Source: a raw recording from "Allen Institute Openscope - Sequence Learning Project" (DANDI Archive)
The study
Head-fixed mice on a running wheel passively watch three 2 s greyscale natural movie clips (A, B, C) while two-photon microscopy images four visual cortical areas at two depths each. Random-order sessions come before and after training sessions, in which A-B-C repeats for 50 min, then 20 min of random order. The study asks whether cortical neurons come to predict a learned sequence, and whether this is common to several areas.

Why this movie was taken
One of many recordings, not selected for what it shows, so it may be uneventful. Training session, repeats 229-239 of 500, 23 min in; 2 earlier training sessions on record. Awake female mouse 688425, 148 days old, Cux2-CreERT2;Camk2a-tTA;Ai93(TITL-GCaMP6f); anteromedial visual cortex (AM), 175 um deep. GCaMP6f in upper-layer excitatory neurons brightens when a cell fires. Left: fluorescence, fixed contrast. Right: same field as dF/F against each pixel's median in this clip, 0% (black) to +32% (white), extra smoothing; flickering speckle is noise. Clip 0 to 59.32 s, 142 frames, about 0.42 s apart, each averaging 4 raw frames, so fast timing is blurred. Pixels 1.21 µm. Motion-corrected by the authors; their cell segmentation failed here. Onsets: A -1.2 s, B 0.8, C 2.8, then each repeats every 6 s (last A 58.8). Recorded running speed 0 cm/s throughout.

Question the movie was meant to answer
Which cells, if any, change brightness, when, and is there any consistent relation to clips A, B or C or their order?

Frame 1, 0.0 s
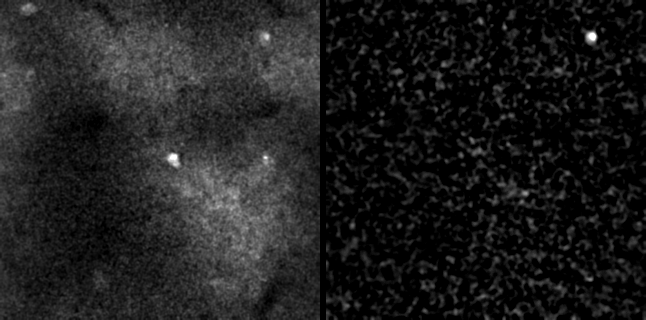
The excitatory neurons here belong to layer 2/3 of AM, a higher visual area that receives input from V1 [PMC8641241], other visual areas and higher-order thalamus. When one fires, calcium enters through voltage-gated channels and binds GCaMP6f. Fluorescence rises within tens of milliseconds to about 0.2 s and decays over a few hundred milliseconds after brief firing, longer after sustained firing. In this mouse line many single spikes go undetected [PMC8060029], so bursts report better. Between somata lies neuropil, the mesh of dendrites and axons that probably supplies the diffuse glow; the dark bands are probably blood vessels or their shadows.

The experiment asks whether a repeatedly seen A-B-C order becomes predictable to these cells. A visual response should recur at the same point in a clip, while anticipation should precede it. Because the order is fixed here, the two are hard to separate without the random-order sessions.

The mouse is stationary, and clip A has been on for 1.2 s. The population is nearly silent: one neuron, toward the upper right, is well above its own median in dF/F and already active as the record opens, so its onset is unseen. The brightest soma, near the centre, shows no comparable rise, so its brightness at this moment is baseline, perhaps from high expression or resting calcium. One event during A cannot yet establish clip tuning.

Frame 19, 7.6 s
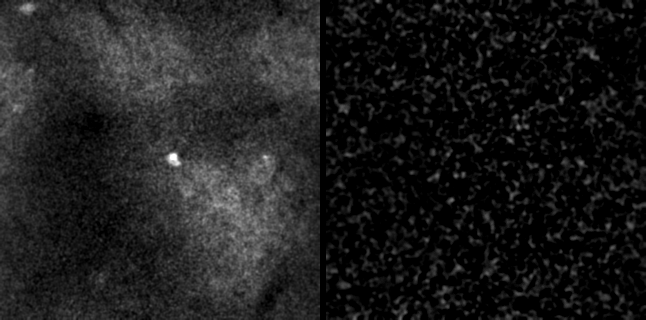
Layer 2/3 activity in AM is sparse and passes between small groups, with most of the population silent. As the first A gives way to B, a source near the right edge fires (0.8-1.3 s). Late in B an upper-centre neuron fires (2.1 s) and its lower neighbour joins (2.5 s), both lasting just into C. During C, a branched process at the upper-right corner brightens (3.8 s), probably a dendrite, followed late in C by a neuron well below the steadily bright soma (4.2-4.6 s). Just after A returns (5.0 s), a neuron above that soma is active, with weaker signals beside it and at lower left; late-C input or the first A images could drive them.

The upper-right neuron from the opening then fires strongly 0.7-1.1 s into A (5.5-5.9 s), having been quiet in between. It fades by 6.3 s as a neighbour to its lower right joins, and the right-edge source follows at 6.7 s, again at the A-B boundary. The same site firing at the same stage of two A's makes a visual response plausible, but two cycles could be chance. By 7.6 s, 0.8 s into B, no cell clearly stands out; the late-B pair would be due from about 8.1 s if clip-locked.

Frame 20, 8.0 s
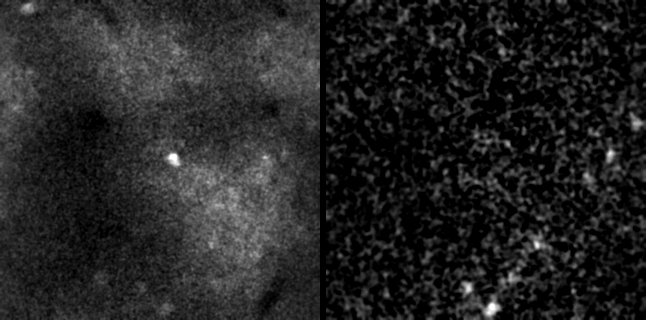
A small, scattered group of layer 2/3 neurons becomes active together about 1.2 s into the second B, ending the quiet at its start. The strongest signal is a soma-sized spot near the bottom edge, which also emerges in raw fluorescence, with a weaker neighbour beside it. Other small sources brighten up the right half of the field, including one at the right edge. All rise within one 0.4 s sample, as expected for GCaMP6f after a brief burst of spikes, and their spacing suggests shared input, probably visual drive, rather than local spread.

The background also lifts by about 5% across the whole field. Vessels and resting somata keep their pattern and position, so synchronous neuropil input or a brain-state change is more likely than a focus shift, although a slight one cannot be excluded and the weaker spots remain uncertain.

None of the strongest spots was noted at this phase of the first B, so clip locking is unproven. The late-B pair, due about now, shows at most a faint rise in its upper cell.

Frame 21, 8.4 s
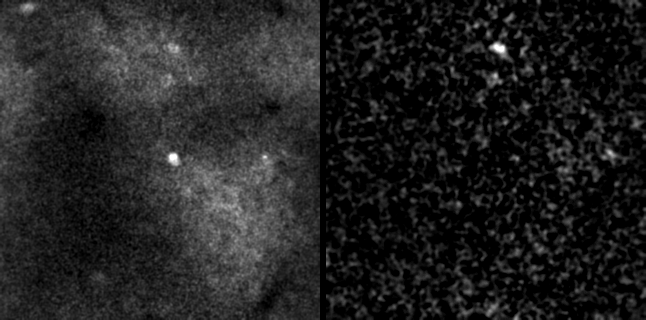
The upper-centre pair of layer 2/3 neurons now fires, about 1.6 s into the second B, close to one full 6 s cycle after its first activity at 2.1-2.9 s. The upper cell rises strongly within one sample, in raw fluorescence as well as dF/F, and its lower neighbour rises more weakly. Having stayed quiet through the start of B, the pair is a good candidate for locking to the sequence. Feature-selective drive from late-B images, relayed through V1 and other visual areas, is probably enough to explain it; anticipation of C, due at 8.8 s, cannot be excluded in a fixed order. Two repeats could still be chance.

The group active at 8.0 s is already fading: the bottom-edge cell is nearly back to baseline and most right-side spots are weaker. Other neurons here, such as the one above the steadily bright soma at 5.0 s, switched off within a single sample too, so this fits brief firing. The brief field-wide lift is subsiding and has not grown into a sustained state change.

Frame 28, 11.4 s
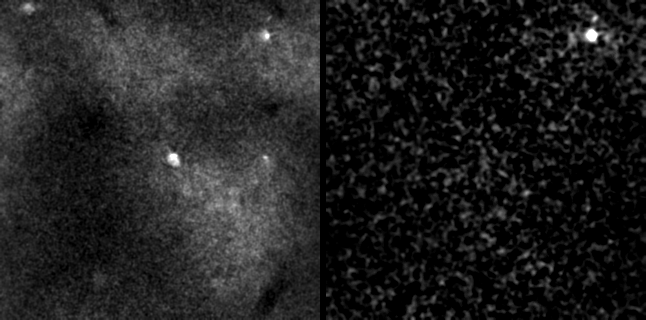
Layer 2/3 activity passes from cell to cell as the second C plays and A returns. The late-B pair does not fire in unison: the upper neuron fades by 8.8 s while the lower one peaks, so each probably follows slightly different late-B images. The lower cell peaks right at C onset, too early for most C-driven input.

At 9.3-9.7 s, 0.5-0.9 s into C, a compact source at the upper-right corner brightens where the branched process lit up in the first C; it shows no branches now, so it may be a separate cell. A soma below it fires only at 9.3 s. At 9.7 s a neuron to the right of the steadily bright soma fires in both views, with a faint cell between the two, and is silent again by 10.1 s. A weaker upper-centre source follows at 9.7-10.5 s, and a neighbour of the 9.3 s soma near A onset (10.9 s).

By 11.4 s, 0.6 s into A, an upper-right neuron fires strongly in both views, with a small companion. It lies at the same site as the opening cell, which has now fired in three consecutive A's, the last two with nearly the same timing.

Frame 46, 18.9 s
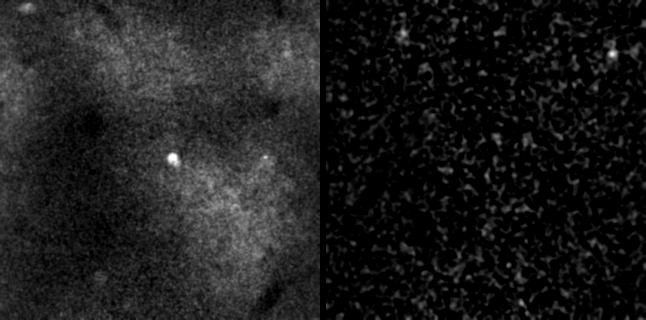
One layer 2/3 neuron now looks tied to clip A. The upper-right cell stays active to 12.2 s, is off by 13.0 s, begins to rise 0.4 s into the next A (17.2 s) and is strong at 17.7-18.1 s, its fourth A in a row. Its neighbour below and to the right outlasts it, still strong at 18.5 s and fading at 18.9 s, just into B. Recurring image-driven input is the simplest explanation, with separate inputs to the two.

The upper late-B neuron also repeats: it fires from 14.3 s, 1.5 s into B, and fades at 15.1 s, just into C, with little sign of its lower partner. The compact corner source follows at 15.1-15.6 s, its third C. The neuron above the steadily bright soma fires at 16.8-17.2 s, as A returns, much as at 5.0 s.

The bottom-edge cell of the 8.0 s group does not recur at 13.9 s; a left-edge neuron is active instead (13.9-14.3 s). The steadily bright soma fires too, 1.4 s into A (12.2 s), gaining about 40% in raw fluorescence while faint dendrites appear around it. It is therefore an active pyramidal neuron with a high resting signal.

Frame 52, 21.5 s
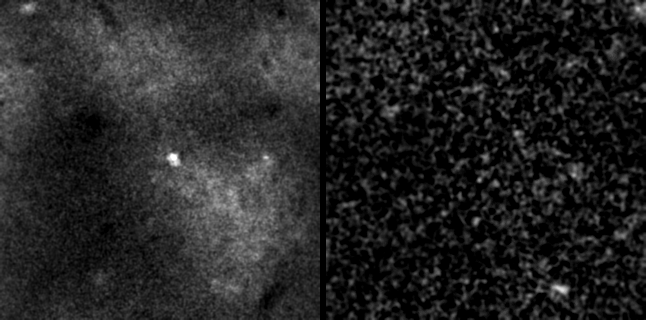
Two layer 2/3 candidates for sequence locking return in the fourth cycle. After near-silence early in B, the upper neuron of the late-B pair fires at 20.2 s, 1.4 s into B, more weakly than before. It stays active at 20.6 s, then fades once C begins. It therefore rises before C can drive it, so late-B images or anticipation of C remain possible. The corner source is active at 21.5 s, 0.7 s into C, so that corner has been active in all four C's, within 0.3-1.0 s of onset.

The left-edge neuron of 13.9 s fires again at 20.2 s, its second consecutive B. The A cell's neighbour, still active at 18.9 s, dims and then weakly reappears at 20.6-21.0 s, so it is not wholly selective for A.

At 21.5 s a source near the bottom brightens as fluorescence lifts by nearly 7% across the field. The steadily bright soma keeps its brightness and the tissue pattern is unchanged, so a brief rise in neuropil activity is more likely than movement.

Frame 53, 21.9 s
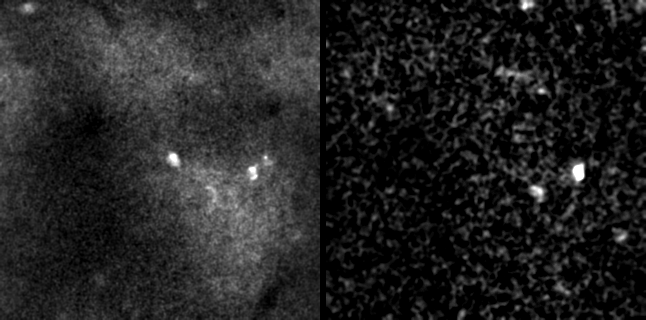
A layer 2/3 neuron to the right of the steadily bright soma fires the strongest burst of this cycle, 1.1 s into C. It goes from at most a faint rise at 21.5 s to the top of the dF/F scale in one sample and is now conspicuous in raw fluorescence, so several spikes in quick succession are likely. A second cell between it and the steady soma brightens as a crescent, consistent with GCaMP6f in the cytoplasm around a dark nucleus. Weaker sources appear at the top edge, in the upper centre and at lower right.

Movement does not easily explain the strong event, because the small bright spot beside that neuron and the resting tissue pattern barely change. The field-wide lift is subsiding and the bottom source has faded, so that was brief.

The same neuron fired 0.9 s into the second C (9.7 s), with the cell between faintly active then as well. C images may therefore drive both, but unreliably, as neither fired clearly in the first or third C; the matching phase returns near 27.9 s.

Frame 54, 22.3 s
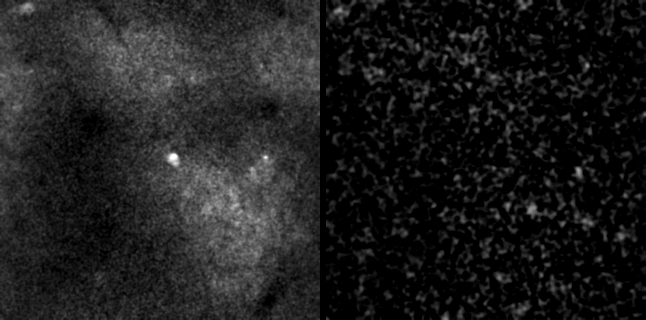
Most of the sources active at 21.9 s are back near baseline 1.5 s into C, so their firing was brief. The neuron to the right of the steadily bright soma falls from the top of the dF/F scale to well under half of it in one 0.42 s sample, leaving a small remnant. The crescent-shaped cell and the weaker top-edge, upper-centre and lower-right sources fade with it.

The fall is fast but not unusual here: the same neuron went dark within one sample after firing at 9.7 s, and the neuron above the steady soma did so after 17.2 s. GCaMP6f clears calcium from a short burst on this time scale, so the decay itself gives no reason to suspect movement, and the steady soma's brightness and the resting tissue pattern did not change through the event. A short, shared burst driven by mid-C images is the simplest reading, to be tested when that phase returns near 27.9 s.

Ahead of A, due at 22.8 s, only a faint source appears where the late-C neuron was active at 4.2-4.6 s.

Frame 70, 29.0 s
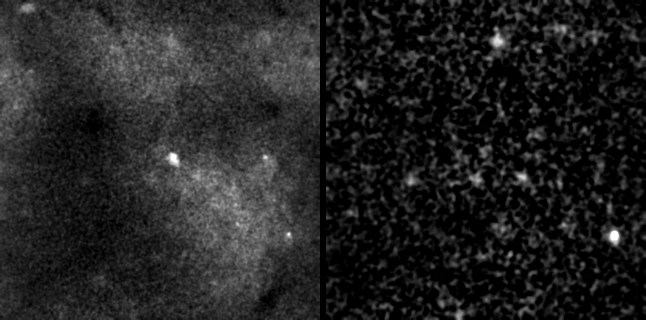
The neuron that best follows clip A does so again. The upper-right cell begins to rise 0.3 s into A, is strong at 23.6-24.0 s and is weak by 24.4 s, its fifth A in a row; its lower-right neighbour joins weakly at 24.0-24.4 s. The repeated timing supports reliable drive from particular A images, though a fixed order cannot exclude sequence effects.

Two thin left-edge processes brighten together as B begins (24.8 s) and again at 25.7 s, probably branches of one neuron outside the field. The left-edge soma beside them fires separately at 25.7-26.5 s, its third consecutive late-B response. The upper late-B neuron fires from 26.1 s, 1.3 s into B, and is fading at 26.9 s, so its activity at C onset is a late-B tail. A right-side neuron, the 9.3 s cell, fires at 26.9-27.3 s as C begins.

At 27.3-27.8 s the corner source is active in a fifth C, and a lower-centre neuron fires strongly. The 21.9 s neuron stays silent, so its C response is unreliable. At 29.0 s a right-edge source and an upper-centre source just above the late-B pair are active, while the steady soma is unchanged.

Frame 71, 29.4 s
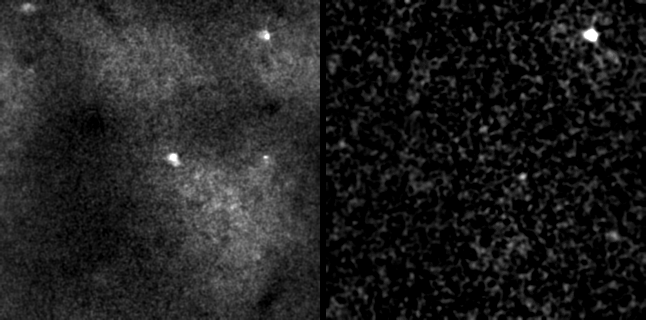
The upper-right layer 2/3 neuron fires to clip A again, its sixth A in a row and the firmest clip relation in this recording. It shows at most a faint rise 0.2 s into A, then by 0.6 s reaches the top of the dF/F scale and is conspicuous in raw fluorescence. Because it was quiet before A onset, this looks like visual drive arriving after the images appear, with no sign of anticipatory firing. An onset response or selectivity for early A images would both fit, and sampling at 0.42 s cannot separate them. A faint signal below and to its right, where the neighbour joined at 17.7 s, is still weak.

The right-edge source drops to a faint remnant and the upper-centre source returns to baseline, so their activity 0.2 s into A was brief. A small source just right of the steady soma, strong late in C at 28.6 s, persists weakly. The rest of the population is quiet, so the A response remains sparse.

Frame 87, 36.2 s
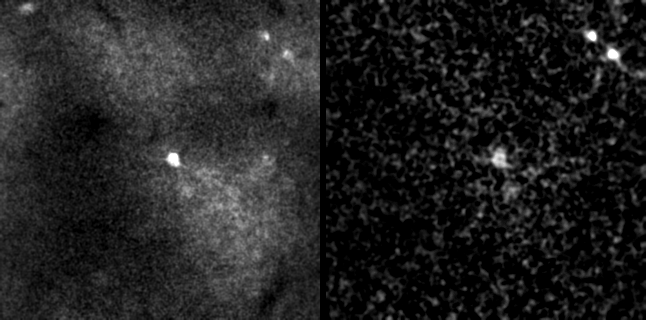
The fixed sequence again recruits its small layer 2/3 groups in order, with near silence between them. The A cell fades at 30.3 s as its lower-right neighbour peaks, and the neighbour alone is active by 30.7 s. Late in B the left-edge neuron fires at 32.0-32.4 s, the upper late-B neuron at 32.4 s, and its lower partner peaks as C begins (32.8 s). The pair starts too early for C to drive it, so late-B images or anticipation remain possible.

The compact corner source is active at 33.2-33.7 s, its sixth C. At 34.1 s, 1.3 s into C, a branched dendrite lights up through the same corner, probably from a neuron beyond the field. Its branches brighten together, consistent with back-propagating spikes or a dendritic calcium event, and fade by 34.9 s. Such branches were seen before only at 3.8 s, so they need not belong to the compact source.

The A cell rises at 35.3 s, its seventh A, and by 36.2 s its neighbour is equally strong, with a thin process. The steady soma fires at 36.2 s, 1.4 s into A, gaining about 40% in raw fluorescence at the same stage of A as at 12.2 s.

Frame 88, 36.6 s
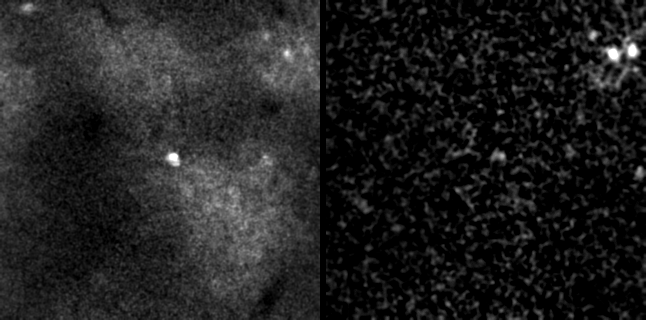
Activity near the upper-right corner passes from the A cell to its neighbours as clip A ends, 0.2 s before B. The A cell falls to a weak remnant in one sample, while its lower-right neighbour stays at the top of the dF/F scale and brightens in raw fluorescence. The neighbour also outlasted the A cell in the previous A, so the pair probably shares some A-driven input but follows slightly later images. It has fired weakly outside A too, so it remains less selective.

A third source, just right of the neighbour, reaches the top of the scale in one sample, with little matching brightness in raw fluorescence, so it is probably a dim cell or process. It lies where the right-edge source fired at 0.8-1.3 s and 6.7 s, again at the end of A. Faint thin branches light up below the two, probably dendrites carrying calcium signals from one or both. The third source's rise precedes B, so late-A images or anticipation would fit, and the fixed order separates neither.

The steady soma dims again after its burst at 36.2 s, as expected of GCaMP6f once firing stops.

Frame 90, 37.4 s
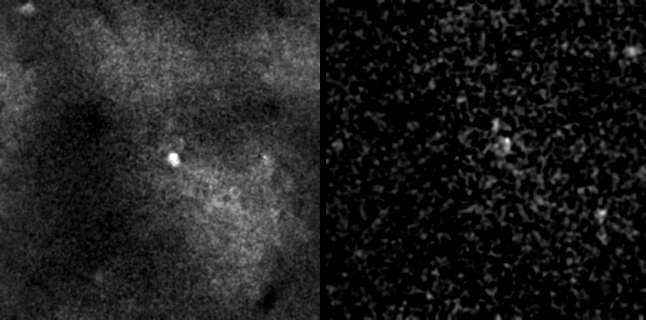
The late-A activity near the upper-right corner switches off cell by cell as B begins. The A cell is near baseline by 37.0 s, 0.2 s into B, and its lower-right neighbour falls to a weak remnant along with the thin branches. The third source stays at the top of the dF/F scale and is faintly visible in raw fluorescence, then dims by 37.4 s. It was already active before B, so B did not start this response. Its later decay probably reflects later or stronger firing, continuing the staggered order from A cell to neighbour to third source. The same order ran at 5.5-6.7 s, so it is a recurring pattern, though absent from most cycles in its last step.

By 37.4 s, 0.6 s into B, a ring-shaped soma just above the steadily bright cell brightens modestly, as expected of cytoplasmic GCaMP6f around a dark nucleus, with a small source above it and another at lower right. The first two lie where sources fired together near A onset at 5.0 and 17.2 s, so their activity now is poor evidence for a B response.

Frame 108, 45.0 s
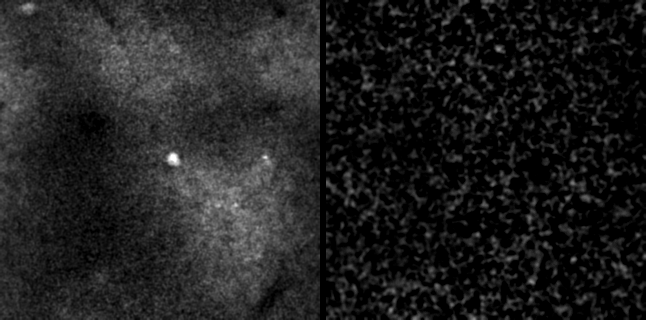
The A cell responds in an eighth consecutive A. It is up 0.4 s into A (41.2 s), strongest at 41.7-42.1 s and declining at 42.5 s, when its lower-right neighbour rises weakly; both are quiet by 42.9 s. Its link to A is firm and its timing close to earlier cycles.

Other sources return at their own times, mostly weakly. The C cell right of the steady soma and the cell between them rise faintly at 39.5-40.0 s, and the late-C neuron below fires at 40.4-40.8 s. At 41.2 s, as A begins, the neuron above the steady soma and two weak sources to its lower left and below are up together; the first two were also active together at 5.0 s.

The late-B pair is the clearest lapse: neither cell fires before C at 38.8 s, and the upper one is only faint at 44.6 s. The corner source is at most faint in the C at 39.5 s. Variable AM responses to identical clips, perhaps through changing arousal, would explain such lapses.

A left-edge source fires at 43.3-43.8 s, 0.5-1.0 s into B. It lies below the late-B left-edge neuron, which is only faintly active afterwards, at 44.2 s.

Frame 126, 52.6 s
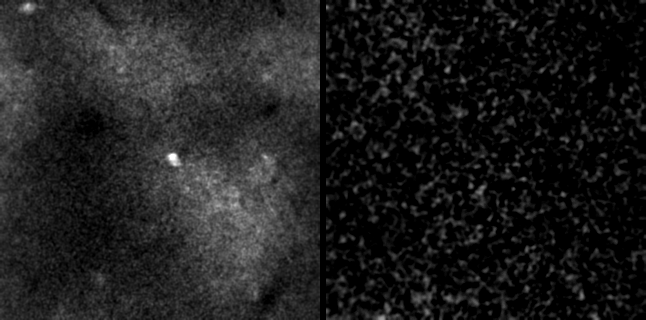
The A cell fires again in its ninth consecutive A, while most of layer 2/3 stays silent. It is quiet 0.5 s before A (46.3 s), tops the dF/F scale and stands out in raw fluorescence 0.7 s into it (47.5 s), and is back at baseline as B begins. Its lower-right neighbour does not join, so their shared drive is inconsistent. Now, 0.2 s before the next A, the cell is still quiet, which again favours image-driven input over anticipation.

The late-B pair recovers: the upper neuron fires strongly at 50.5 s, 1.7 s into B, with its lower partner, and both fade just into C (50.9 s). Two left-edge sources precede it, the lower at 49.6 s and the upper weakly at 50.1 s, each near its earlier time in B.

C-linked activity is variable. The corner source is active at 45.4-45.9 s but absent from the next C. The C cell right of the steady soma is weakly active at 45.9 and 51.7 s, when a cell below and to its right fires strongly.

At 47.1 s, 0.3 s into A, a small scattered group brightens weakly, including a ring-shaped soma above and left of the C cell.

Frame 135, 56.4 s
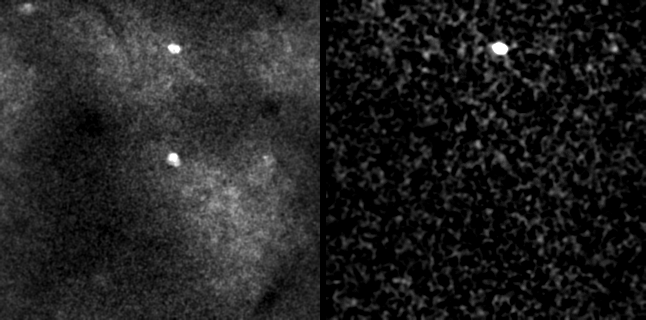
The layer 2/3 group near the upper-right corner repeats its handover through clip A, in the staggered order seen at 5.5-6.7 and 36.2-37.4 s. Silent 0.2 s into A, the A cell is up weakly by 0.6-1.1 s, its tenth consecutive A, and its lower-right neighbour is stronger. By 1.9 s (54.7 s) the A cell has faded, and the neighbour and third source are bright, with thin branches below that are probably dendrites. The third source alone stays strong 0.3 s into B and is fading by 0.7 s. It rose before B, so late-A drive is likeliest, though anticipation cannot be excluded.

The steady central soma fires its strongest burst at 54.3 s, 1.5 s into A, gaining over 40% in raw fluorescence as several of its dendrites light up, probably through back-propagating spikes. It fired at this stage of A at 12.2 and 36.2 s, so sparse, unreliable late-A drive is likely.

At 55.5 s the lower left-edge source fires weakly, at its usual time in B. Then, 1.6 s into B (56.4 s), the upper late-B neuron matches the steady soma in raw fluorescence, suggesting several spikes. It precedes C by 0.4 s; its gain varies between cycles while its timing holds.

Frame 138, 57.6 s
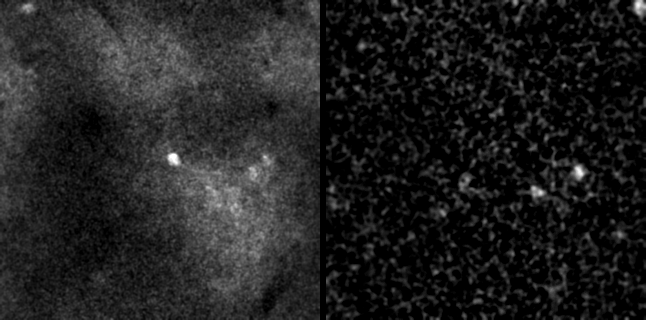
The late-B pair fires in its usual order: the upper neuron leads 0.4 s before C, then its ring-shaped lower partner joins at C onset (56.8 s), as at 2.1-2.5, 8.4-8.8 and 32.4-32.8 s. C images cannot yet have driven either, so staggered late-B drive remains the simplest explanation, though a fixed order cannot exclude anticipation. By 0.4 s into C the lower cell is silent and the upper is fading, so C does not sustain them.

Activity then moves to other cells. The compact corner source begins to brighten at 0.4 s and is stronger at 0.8 s, close to its earlier C times after missing only the previous C outright. The right-side neuron fires at 57.2 s, as it did near C onset at 9.3 and 26.9 s. By 57.6 s the neuron right of the steady soma and the cell between them brighten together. The neuron has now been active 0.7-1.2 s into six of ten C's (9.7, 21.9 and 57.6 s strongly), and its partner in most of these. This makes C drive the best explanation, with strength varying widely from cycle to cycle.

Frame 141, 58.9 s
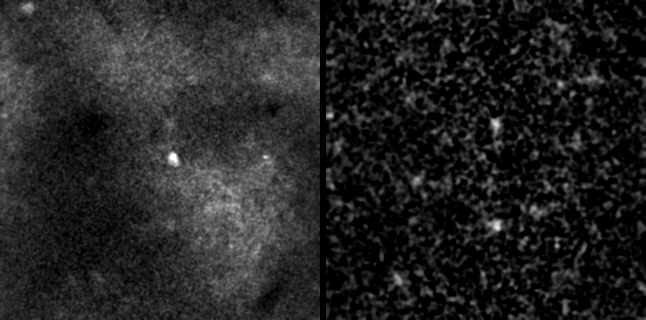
The C-associated cells switch off well before C ends, and layer 2/3 then stays almost silent. By 1.3 s into C (58.1 s) the corner source is nearly dark and the two cells right of the steady soma are at most faint remnants, so their firing was brief, as in earlier C's.

At 58.9 s, only 0.1 s into A, a neuron above the steady soma brightens in both views, with lower-centre and lower-left sources. This combination is familiar: the same neuron fired as A began at 5.0, 17.2 and 41.2 s, the lower-left sources at 5.0 s, and the lower-centre source at 41.2 and 47.1 s. The group therefore probably responds to the switch from C to A. Each sample spans 0.4 s, so the first A images, late-C input or anticipation could each start it. Fluorescence also lifts by over 5% field-wide while the steady soma and tissue pattern stay the same, so shared neuropil input is more likely than movement.

The A cell itself is still quiet. A faint spot below it at 58.5-58.9 s lies at the right-side neuron that fired at 57.2 s, so there is no anticipatory firing by the A cell.

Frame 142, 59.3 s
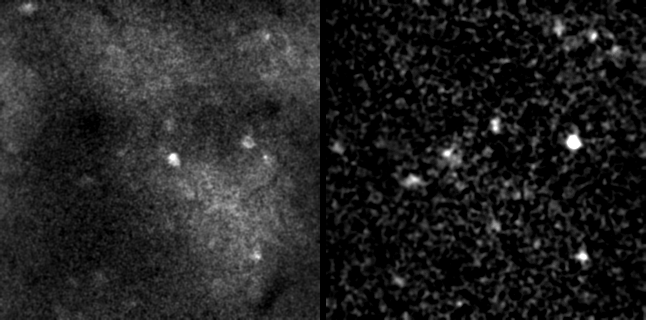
Early in the last clip A, layer 2/3 moves from near-silence to scattered firing. At 0.5 s, a neuron to the right of the steady soma goes from at most a faint rise to the top of the dF/F scale in one sample and stands out in raw fluorescence. It lies about 35 µm from the C cell and is a different neuron; a weak ring at its site brightened 0.3 s into A at 47.1 s, so early-A drive is possible.

The neuron above the steady soma remains active, now as two adjoining spots, while the lower-centre source fades. A source at lower left that was up near A onset at 5.0, 41.2 and 47.1 s strengthens, and new sources appear left of the steady soma and at lower right. The steady soma and the tissue pattern are unchanged, so a shared response to A's start, perhaps enhanced by a brief change in brain state, is more likely than movement.

Upper-right sources also brighten, including the A cell in an eleventh consecutive A, near its usual onset time. It was dark at 58.9 s, 0.1 s into A, so it did not anticipate the clip. The recording ends before this response can be followed.

